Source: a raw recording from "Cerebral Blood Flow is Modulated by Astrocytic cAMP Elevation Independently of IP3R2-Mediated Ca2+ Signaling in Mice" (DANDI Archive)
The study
Astrocytes wrap the brain's blood vessels. The authors ask whether raising astrocyte cAMP with bPAC, a bacterial enzyme that makes cAMP under blue light, changes vessel diameter in mouse cortex, and whether this needs calcium release through the IP3 receptor type 2.

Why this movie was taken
It is one of many recordings and was not chosen for what it shows. It comes from the control group for the bPAC mice, which tests what the blue light does by itself. The mouse is a female C57BL/6J, 10 weeks old, awake; somatosensory cortex is seen from above with a one-photon macroscope. A red astrocyte calcium indicator brightens as calcium rises; vessels are dark and single cells are not resolved. Left: fluorescence. Right: smoothed change from the first 14 s (mid-grey none, white brighter, black dimmer; -20% to +20%). The clip runs 0 to 89.4 s in 150 frames, about 0.6 s apart, each averaging three raw frames. Blue light is on from 14.2 to 15.2 s; the even flash then is light leaking into the camera. Motion and bleaching are uncorrected; these and blood volume also change brightness. Scale not recorded; the view may be rotated or mirrored.

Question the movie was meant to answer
In a control mouse, does astrocyte calcium fluorescence or the appearance of the vessels change after the blue-light pulse, and if so when and where?

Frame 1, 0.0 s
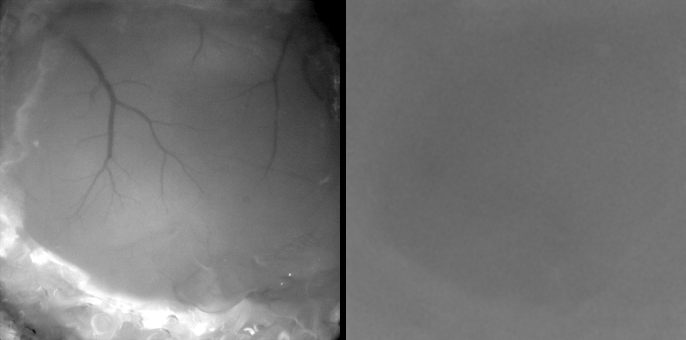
Astrocytes tile this cortex and wrap its vessels with endfeet, so their pooled calcium indicator gives the diffuse glow across the window. Pial vessels cross it as dark, tapering trees because haemoglobin absorbs light; one frame cannot tell arteries from veins. In other work, astrocyte calcium rises largely through IP3 receptor type 2 stores (PMC12293227), often when noradrenaline reaches the cortex during arousal or movement, and endfeet can release vasoactive signals. Smooth muscle sets arterial diameter, and local blood volume in turn alters how much fluorescence escapes the tissue.

The experiment asks whether astrocyte cAMP can move vessel diameter. This control mouse should lack bPAC-driven cAMP synthesis, so the pulse at 14.2 s tests light itself: heating, direct effects on vessels or the indicator, or the awake animal seeing or reacting to it.

Now the tissue is quiet before the pulse, with no focal calcium event or vessel-shaped change. The cortex sits about 3 to 4% below its own 14 s average and the tissue outside it only about 1% below, so signal must be higher later in the baseline, mainly in the brain. This starting level may be closer to rest than the average is.

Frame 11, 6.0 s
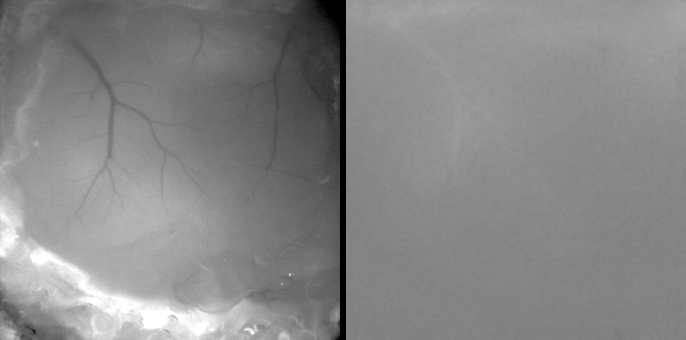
The cortex brightens spontaneously, about 8 s before the blue pulse, so light cannot be the cause. Signal stays nearly flat for about 3.5 s, then accelerates, gaining roughly 4 to 5% around the trunk between 4.8 and 6.0 s. The rise shows first at 4.8 s along the margin where the main trunk enters, then in the cortex, with only about 1% in the tissue beyond the lower border. An arousal or movement signal, such as noradrenaline, could raise calcium in many astrocytes together, but no behaviour is recorded. A fall in blood volume would brighten the tissue too, and the margin's lead could reflect movement or changed illumination there.

The trunk now rises slightly more than its surroundings. At 5.4 s the second large vessel and the first branch also lose a similar share of their darkness, about 5 to 9%, while no vessel changes width measurably. That suggests a change in blood content or light path shared by the vessels, more than calcium in this trunk's endfeet or its narrowing alone. If the rise keeps growing and spreads through the tissue, astrocyte calcium remains a good explanation.

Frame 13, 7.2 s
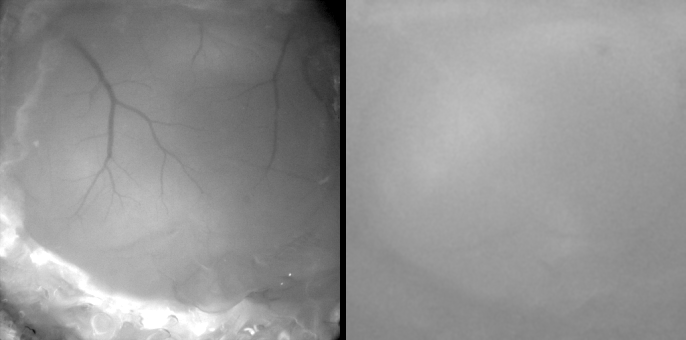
The cortical brightening has grown into a broad, tissue-wide rise, still about 7 s before the blue pulse, so it belongs to the mouse's spontaneous activity. Signal climbs steadily over 1.2 s to about 8% above baseline around the main trunk and its first branches, and 4 to 6% elsewhere in the cortex. Tissue beyond the lower edge reaches less than 2%, which argues against a simple lamp or camera drift and places most of the change in the brain.

The pale line along the trunk is largely swallowed by this patch, so endfeet or trunk narrowing are less needed to explain it; the vessels keep their width. A pooled astrocyte calcium rise is likely, but it is not the only candidate. Blood leaving the tissue would also brighten it, and cortex labelled with calcium-insensitive GFP shows strong responses at locomotion onset for haemodynamic reasons (PMC12119086). Arousal-driven noradrenaline probably contributes, perhaps with movement: faint edge-like changes appear low in the window, although the brain shifts very little.

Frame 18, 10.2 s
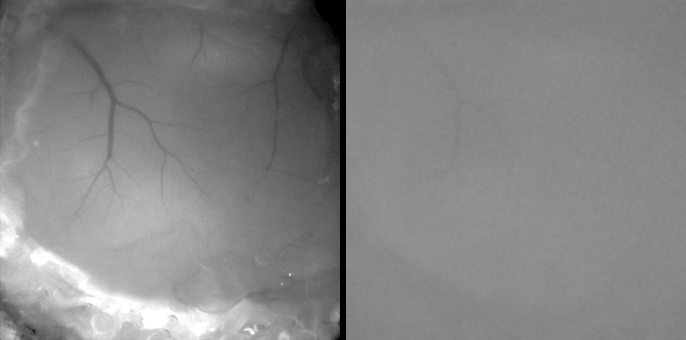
The spontaneous rise peaks near 7.8 s, at nearly 10%, in a patch around and just beside the lower trunk, then fades across the cortex to about baseline by 10.2 s, still 4 s before the blue pulse. As it fades, the main trunk, its fork and first side branch emerge as a dark tree in the change map, faint by 8.4 s and clear by 9.6 s. The second large vessel looks almost silent there because it is paler to begin with, but relative to its own resting contrast it darkens by the same share, about 7 to 11%. The response is therefore shared by both trees and does not mark the trunk as an artery.

The vessels probably hold more haemoglobin. In awake mice, haemoglobin in pial arteries and veins peaks about 3 s after running begins (PMC11931294), which would fit if the mouse moved near 6 s. Width does not grow measurably, so dilation is not shown; part of the added contrast may simply come from brighter tissue around an absorbing vessel.

The tissue's fall probably mixes falling astrocyte calcium with added blood, since decay within about 2 s is quick for astrocytes. Order alone does not show that astrocytes caused the vessel change.

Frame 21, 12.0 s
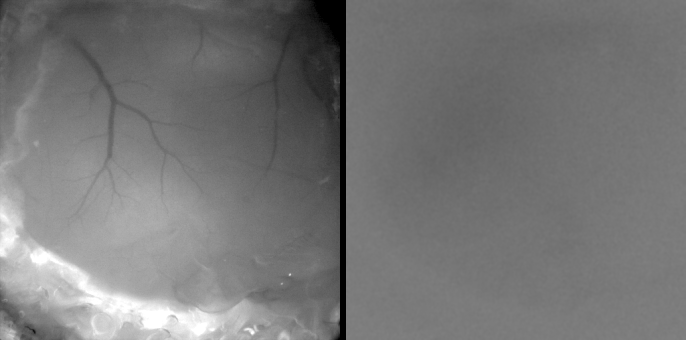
The cortex falls back to the level it held at the start of the movie, still more than 2 s before the blue pulse. Signal drops across the window, most in a broad patch around the main trunk and first branches, where it ends nearly 4% below the 14 s average. That average includes the earlier peak, and the first seconds were equally far below it, so this is a return to rest and not a dip in astrocyte calcium.

The dark tree fades by 10.8 s and merges into the patch by 11.4 s. The trunk and the second large vessel both regain their resting contrast, so the extra blood or absorption seen in them has passed. Their width is unchanged. Blood spreading into small vessels could have hastened the tissue's fall, but nothing here requires it.

Falling astrocyte calcium probably accounts for part of the dimming. The weaker change over the tissue beyond the lower edge argues against lamp drift alone, though the field-wide part could include it.

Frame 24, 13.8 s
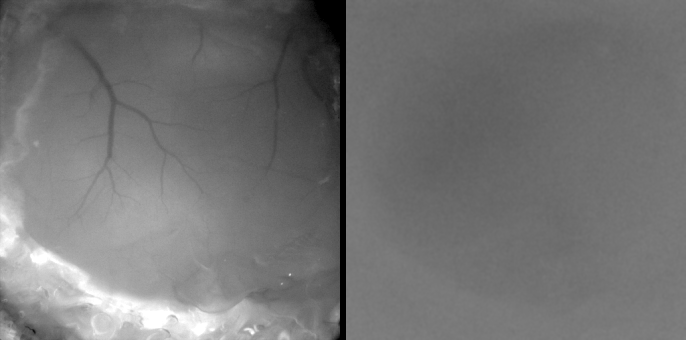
The cortex holds its resting level through the last moment before the blue pulse. Signal settles about 4.5% below the baseline average around the main trunk, within 1% of where the movie began, and changes far more slowly than before 12 s. The pattern is the same as at the start too: lowest around the main trunk and first branches, shallower toward the lower border, and only about 1% below average in the tissue beyond.

This matching map shows that the brain carried the earlier event and has now come out of it. The cortex looks dim because the event raised the average it is compared with, so neither low calcium nor lingering blood is needed to explain it. Bleaching may add a little. No vessel tree stands out and the trunk keeps its width.

The pulse will therefore reach a cortex near rest, though one that has just shown it can brighten by over 10% on its own. A light effect would need distinct timing or location to be told apart.

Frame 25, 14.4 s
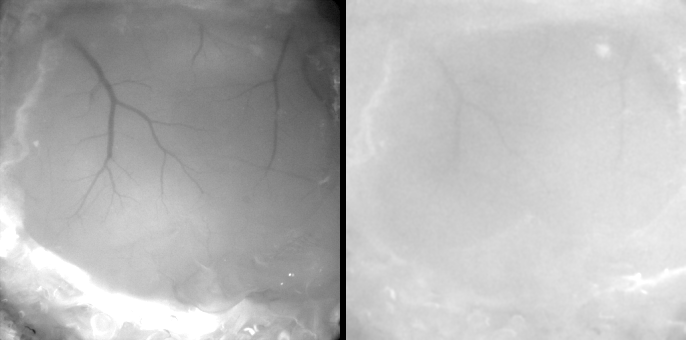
The blue pulse has just reached the cortex, and the jump is mostly light entering the camera, not a cellular response. Signal leaps from a few percent below baseline to well above it within one 0.6 s frame, in the cortex and the tissue beyond its border alike, by about 13 to 16%; an astrocyte calcium wave would not be expected to rise everywhere at once or involve that tissue equally.

Both large vessels now stand out as darker trees in the change map. Blood probably absorbs much of the blue light, or of any fluorescence it excites, so vessels gain less than the surrounding tissue. This need not mean dilation, and vessel width looks unchanged. The edge of the window and a strip of tissue outside the cortex brighten most, probably by scattering the light.

Astrocyte calcium and blood volume cannot be judged until the light goes off.

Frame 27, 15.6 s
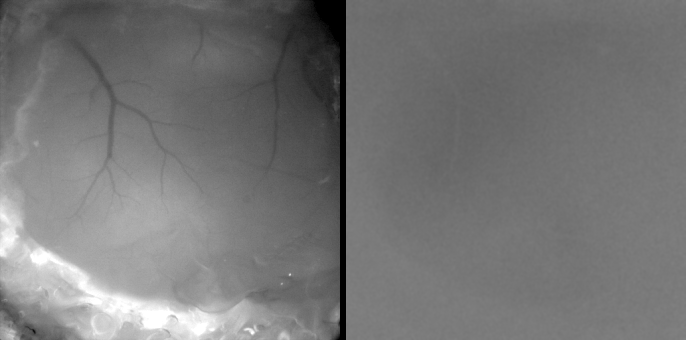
With the blue light off, the cortex is back at the resting level it held before the pulse, and no immediate astrocyte calcium response is visible. The jump collapses across cortex and surrounding tissue together, and both vessel trees lose their dark outline. That confirms the flash was leaked light; the intermediate level at 15.0 s probably reflects a frame only partly exposed to it. Signal sits within about 1% of its value at 13.8 s, with the same pattern, lowest around the main trunk.

The lower trunk now shows as a faint pale line, dimming less than the tissue beside it. Its contrast is about 5% below its usual value, close to what it lost as the spontaneous brightening began, and its width is unchanged. A little less blood or absorption in the vessels would do this. A light-evoked constriction is possible but unproven, and only 0.4 s after the pulse, slower responses could still follow.

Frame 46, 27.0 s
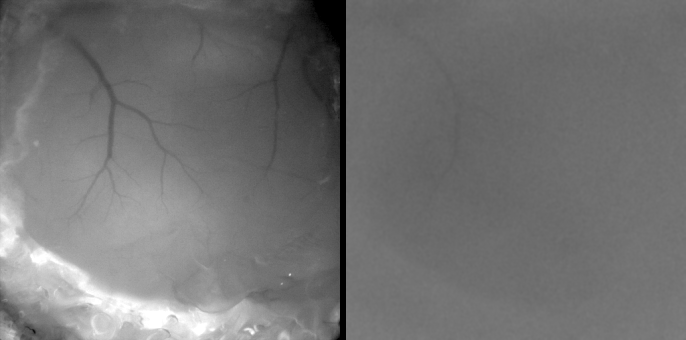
The cortex shows no astrocyte calcium rise over the 12 s after the blue pulse. It stays close to its pre-pulse level, within about 1% to 24.0 s, with a shallow low near 17.4 s. It then lifts by about 3% to a small crest at 25.8 s and returns by 27.0 s. A light response would more likely start soon after the pulse, so this small swing is probably spontaneous.

The vessels change their contrast meanwhile. The trunk's pale line is present to about 20.4 s, is lost at 21.6 s, returns by 25.2 s, then gives way within 1.8 s to a faint dark tree that includes the fork and first branch. The second large vessel loses the same share of contrast at 25.2 s, about 6%, and gains a little at 27.0 s. The trunk probably holds less and then more blood, with no measurable change in width. Vascular oscillation at 0.05 to 0.25 Hz is known in awake mouse cortex (PMC12361817) and would explain the reversal, which weakens a light-evoked constriction. The brain shifts too little here to account for it.

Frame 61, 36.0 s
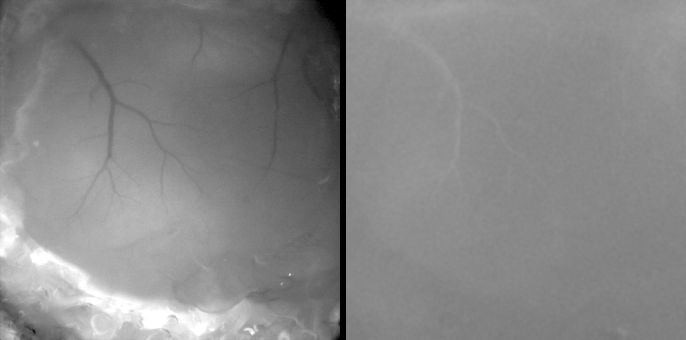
The cortex briefly brightens around 30.0 to 30.6 s, dims again by 31.2 s, returns to its resting level near 32.4 s, then climbs to 1 to 3% above its baseline average by 36.0 s, mostly in the last 1.2 s. This late rise, over 20 s after the blue pulse, resembles the spontaneous one at 6 s: quick, broad, first visible along the margin where the trunk enters, and accompanied by a pale trunk. A very small sideways shift of the brain begins at 34.8 s, so the mouse probably moves. In other work, astrocyte calcium lags running by several seconds (PMC10278990), so the first second may owe more to blood or illumination than to calcium.

The vessels flip too, from a pale tree at 29.4 to 30.0 s to a dark one at 31.2 s, then pale again from 33.0 s and strongly so by 36.0 s. At 31.2 s every vessel measured, including the second large one, deepens by a similar 11 to 17% without widening. Defocus would broaden thin vessels as it fades them, which does not happen, so shared blood content or absorption is the likelier source. At 36.0 s the main trunk fades more than the second vessel and its upper part looks about 5% narrower; constriction is possible, but the shift makes that uncertain.

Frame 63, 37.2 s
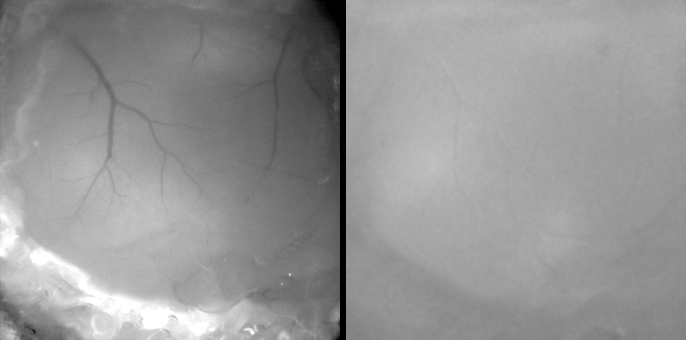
The cortex enters a second broad, spontaneous-looking brightening, about 22 s after the blue pulse. Over 1.2 s the signal rises from 1 to 3% above baseline to 5 to 8%. The rise is strongest in a diffuse patch beside the lower trunk, where the event at 7.8 s also peaked, with a weaker patch near the lower edge of the cortex. Tissue beyond that edge rises only about 2%, so lamp drift alone is unlikely. Astrocytes in this region may be raising calcium together, perhaps because noradrenaline arrives during arousal or movement, and blood leaving the tissue could add to the brightening. A similar event occurred without blue light, so light need not be the trigger.

The pale vessel tree weakens within 0.6 s and starts to reverse, leaving thin pale and dark lines along parts of the trunk and first branch. The slight sideways shift still present can produce such paired lines. The lower trunk and the second large vessel are already darker than usual by 6 to 7%, while the upper trunk is only back to normal, so the vessels are probably starting to refill. Dilation could follow, as suspected after the first event, but no width increase is visible yet.

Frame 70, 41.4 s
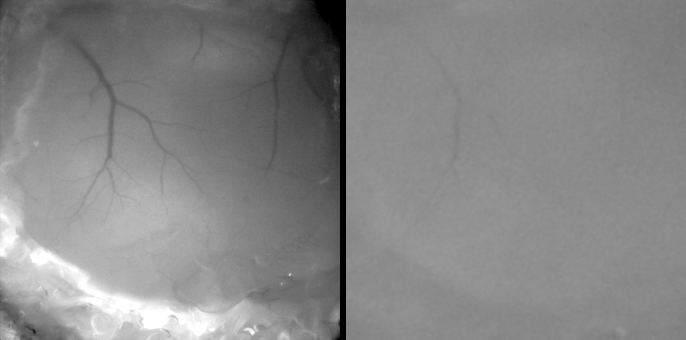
The second spontaneous event spreads, peaks and fades, much as the one before the blue pulse did. The signal spreads from beside the lower trunk to most of the exposed cortex, peaks at 39.0 s about 11% above baseline around the trunk, then falls to just above baseline by 41.4 s. Tissue beyond the lower border rises only about 3%, so the change lies mainly in the brain. A pooled astrocyte calcium rise driven by arousal or movement remains likely, mixed with an unknown share from blood.

A dark tree appears along the trunk and first branch by 37.8 s, and the second large vessel darkens as well. Relative to their resting contrast, the lower trunk, first branch and second vessel all deepen by about 12 to 17%. This comes about 3 s after the brain shift that began at 34.8 s, close to the 3 s haemoglobin peak that pial arteries and veins show after running begins (PMC11931294). The vessels therefore probably hold more blood, though brighter tissue around them also raises their contrast. No vessel widens, so dilation is not demonstrated. The tree persists as the tissue signal falls, so added blood may hasten that fall. A light trigger is not needed.

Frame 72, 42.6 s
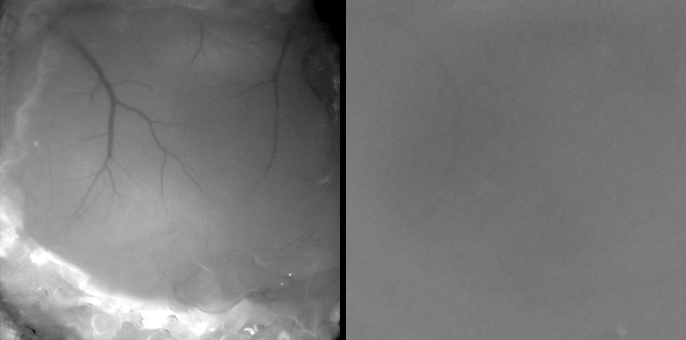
The cortex comes out of its second spontaneous event and is almost back to its resting level, repeating the sequence that came before the blue pulse. Signal falls within 1.2 s from just above baseline to about 3.5% below it around the trunk, close to where it stood before the event. The fall is largest around the main trunk and first branches, while tissue beyond the lower border changes less, so much of the change lies within the brain.

The trunk, its forks and the first branch stand out clearly as a dark tree at 42.0 s, and the second large vessel deepens by the same share, about 8 to 13%. All of them fade together by 42.6 s. A short-lived rise in blood content across the surface vessels would explain this, and blood in smaller vessels may have helped to darken the tissue. No vessel widens.

So quick a fall is unlikely to be declining astrocyte calcium alone; blood absorption probably adds to it. Because the same pattern preceded the pulse, it is no evidence of a light effect.

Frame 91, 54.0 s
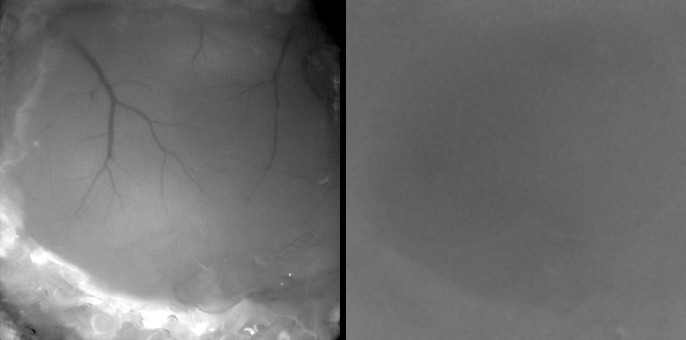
The cortex drifts slightly below its earlier resting level, about 30 to 40 s after the blue pulse. Signal hovers near rest to 45.0 s, sags to its lowest at 49.8 s, about 7% below the baseline average around the main trunk and first fork, then recovers by about 1% at 54.0 s. It started the movie about 4% below, so the true drop beyond rest is only some 2 to 3%. So slow a sag suits astrocyte calcium declining after the second event, or a modest rise in blood volume.

The dip ends at the cortical border, so part of it belongs to the brain. Tissue beyond dims by about 1% compared with the start, so bleaching or lamp drift probably deepens the dip.

The vessels reverse once within this interval: a pale line along the trunk at 44.4 s becomes a faint dark tree at 45.6 s, gone by 46.8 s. The second large vessel follows both steps by similar shares, about 4 to 7%, and no vessel changes width. Brief spontaneous fluctuation in blood content is the simplest reading. No lasting vessel change follows. A slow light effect cannot be excluded, but ongoing spontaneous activity is simpler.

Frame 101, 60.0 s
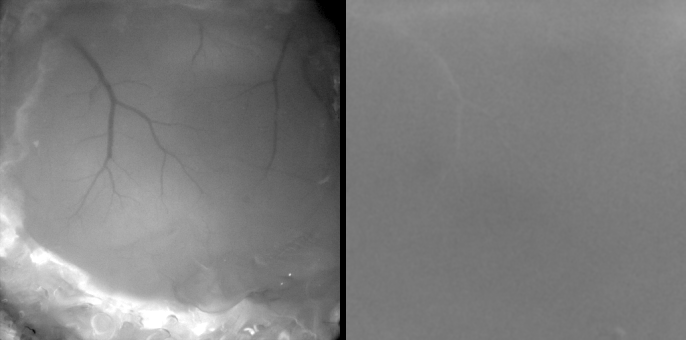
The cortex rises out of its low level about 45 s after the blue pulse, in a way that resembles the lead-in to both earlier spontaneous events. The slight recovery at 54.0 s did not last: signal stays low until 57.0 s, steps up by nearly 2% at 57.6 s, then climbs faster after 58.2 s, to within about 1% of its baseline average by 60.0 s. The step is about 4% along the margin where the trunk enters and at the upper window edge, so movement or illumination contributes, and a slight sideways brain shift by 60.0 s supports movement. Within the cortex, falling blood volume, rising astrocyte calcium, or both could follow.

The main trunk turns pale, faintly at 57.6 s and with its fork and first branch by 58.8 s. The second large vessel loses a similar share of its smaller contrast at 58.8 s, about 6 to 12%, so the change is not selective for the trunk. Less blood in the surface vessels would explain this; a shared fall in tone is not proved, because no vessel narrows measurably. The recurrence favours spontaneous activity over a delayed light effect.

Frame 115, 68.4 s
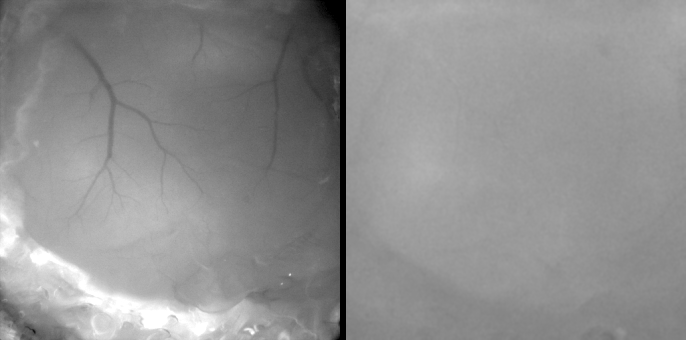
The cortex runs through two quick brightness cycles, about 46 to 54 s after the blue pulse. Signal reaches about 2.5% above baseline at 61.2 s, falls back to its resting level, nearly 5% below, around the main trunk by 65.4 s, then climbs to over 5% above baseline by 68.4 s, strongest beside the lower trunk as in both large events. Tissue beyond the lower border changes less, so much of this arises in the brain.

Vessel contrast reverses in step. A pale tree accompanies the first rise, a dark one is strongest at 62.4 s as the tissue falls, and a pale one with both forks appears from 66.0 s as the tissue rises again. Both large trees take part by similar shares, up to about 15% darker at 62.4 s and 6 to 12% paler at 66.6 s, with little change in width. Haemoglobin filling and leaving the surface vessels, followed by smaller vessels, would explain this, since falling blood volume also brightens tissue. The spacing of 7 to 8 s fits the vasomotion band. A sideways brain shift at 66.0 to 67.2 s, the largest so far but still only a few percent of the trunk's width, suggests that the mouse moved as the second rise began, so astrocyte calcium may contribute. With similar swings before the pulse, a light effect is unlikely.

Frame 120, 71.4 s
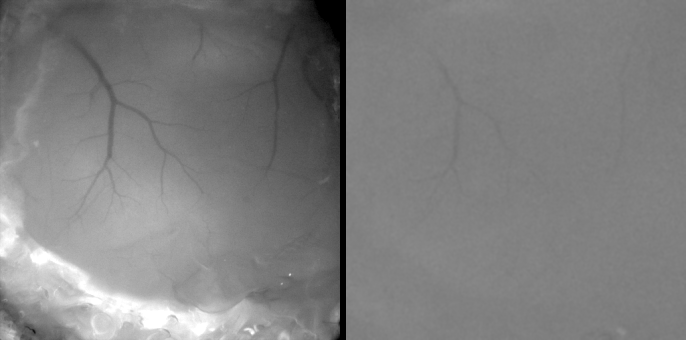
The cortex completes a third spontaneous-looking event, peaking at 69.0 s at about 7% beside the lower trunk and returning to about baseline by 71.4 s. The fall is gradual at first, then sharp in the last 0.6 s. Tissue beyond the lower border also falls, though less, so a small lamp change may add to that final step.

The main trunk, its fork and first branch turn dark by 69.0 s, while the tissue is still at its peak, are darkest at 69.6 s and remain so to 71.4 s. The second large vessel deepens by an equal share, about 15 to 19% at 69.6 s. Both trees therefore probably gain haemoglobin together, about 3 s after the brain shift of 66.0 to 67.2 s, as expected after a bout of movement. The trunk does not widen, and it even looks 4% narrower at 69.6 s, so dilation is not shown. Blood in smaller vessels and declining calcium may then dim the tissue.

The three large peaks, near 7.8, 39.0 and 69.0 s, are 30 to 31 s apart. The interval containing the blue pulse matches the next one, so light apparently neither triggered nor shifted this activity. Three events cannot establish a rhythm, and smaller brightenings at 30.0 and 61.2 s fall between them.

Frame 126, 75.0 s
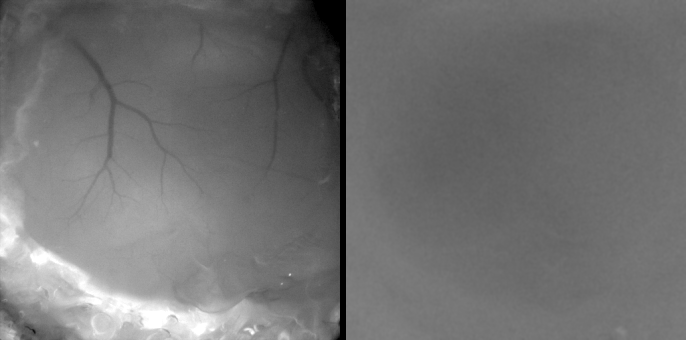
The cortex returns to its resting level after its third spontaneous-looking event, in the same order seen before the blue pulse: vessels darken, then the tissue fades. Signal falls over 3.6 s from about baseline to nearly 5% below it around the main trunk and first branches, within 1% of where the movie began. The dark tree is still clear at 72.0 s, then merges into its surroundings by 72.6 s. Astrocyte calcium falling back to rest probably accounts for part of this, with some blood remaining in small vessels; the frames cannot separate the two.

The tree returns faintly at 73.8 s and is nearly gone 0.6 s later. The second large vessel takes part in this too, by a share at least as large as the trunk's, and neither widens, so a brief shared change in blood content explains it better than tone in one artery.

The patch fades near the lower cortical border, but tissue beyond also dims a little, so bleaching or lamp drift may add. Almost a minute after the pulse, this recurrence gives no evidence of a light effect.

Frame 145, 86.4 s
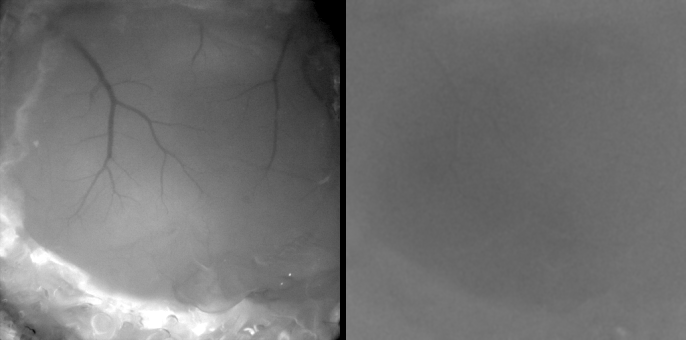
The cortex stays near its resting level after the third event, as it did after the second, with smaller swings on top. Signal around the main trunk is lowest at 76.8 s, lifts by about 3% to 78.6 s, sinks again to a low at 83.4 s, lifts by 2% at 84.6 s and ends about 5% below the baseline average. No broad astrocyte calcium rise interrupts this.

The surface vessels gain and lose contrast alongside. The trunk and its branches are palest at 78.0 s as the tissue brightens, dark at 79.8 to 80.4 s before the tissue dims fully, dark again at 83.4 s, then pale with the fork at 84.0 to 84.6 s. The second large vessel follows by the same share, about 7 to 11% paler at 78.0 s and 5% paler at 84.6 s; it only looks quiet because its shadow is weaker. The roughly 6 s spacing fits the vasomotion band, with blood content rising and falling across both trees and width nearly constant.

The dip still ends near the lower cortical border, so blood volume or calcium within the brain probably contributes, with some bleaching possible. More than a minute after the pulse, nothing distinguishes this from earlier quiet periods.

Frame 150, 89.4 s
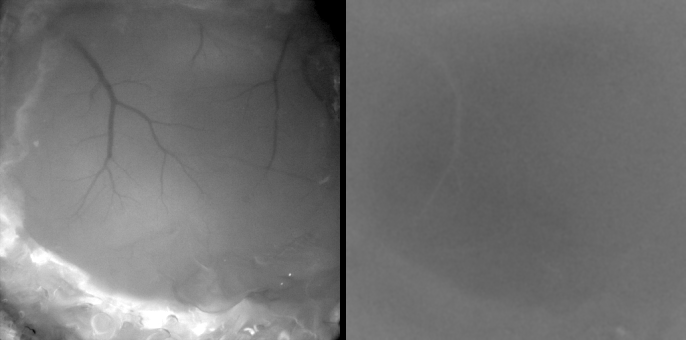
The cortex ends the movie near its resting level, about 74 s after the blue pulse. Signal around the trunk sinks to nearly 7% below the baseline average at 88.2 s, then lifts by about 2% at 89.4 s, and no broad astrocyte calcium rise appears. Since the movie began about 4% below, and bleaching or drift probably added some dimming, this is at most a small dip below rest. The trunk goes from a faint dark line at 88.2 s to a pale one with its lower fork at 89.4 s, losing about 8% of its contrast without measurable narrowing. Less blood in it, as in the earlier swings, would explain this. The second large vessel was also dark at 88.2 to 88.8 s and has returned to normal by the last frame, so this one frame cannot show that the trunk acts alone.

Pale trees accompanied earlier brightenings, but the clip stops before showing whether one follows.

Overall, this control cortex shows no distinct calcium or vessel response to the pulse: its swings began beforehand and recurred afterwards. One recording with such large spontaneous activity could still hide a small light effect.

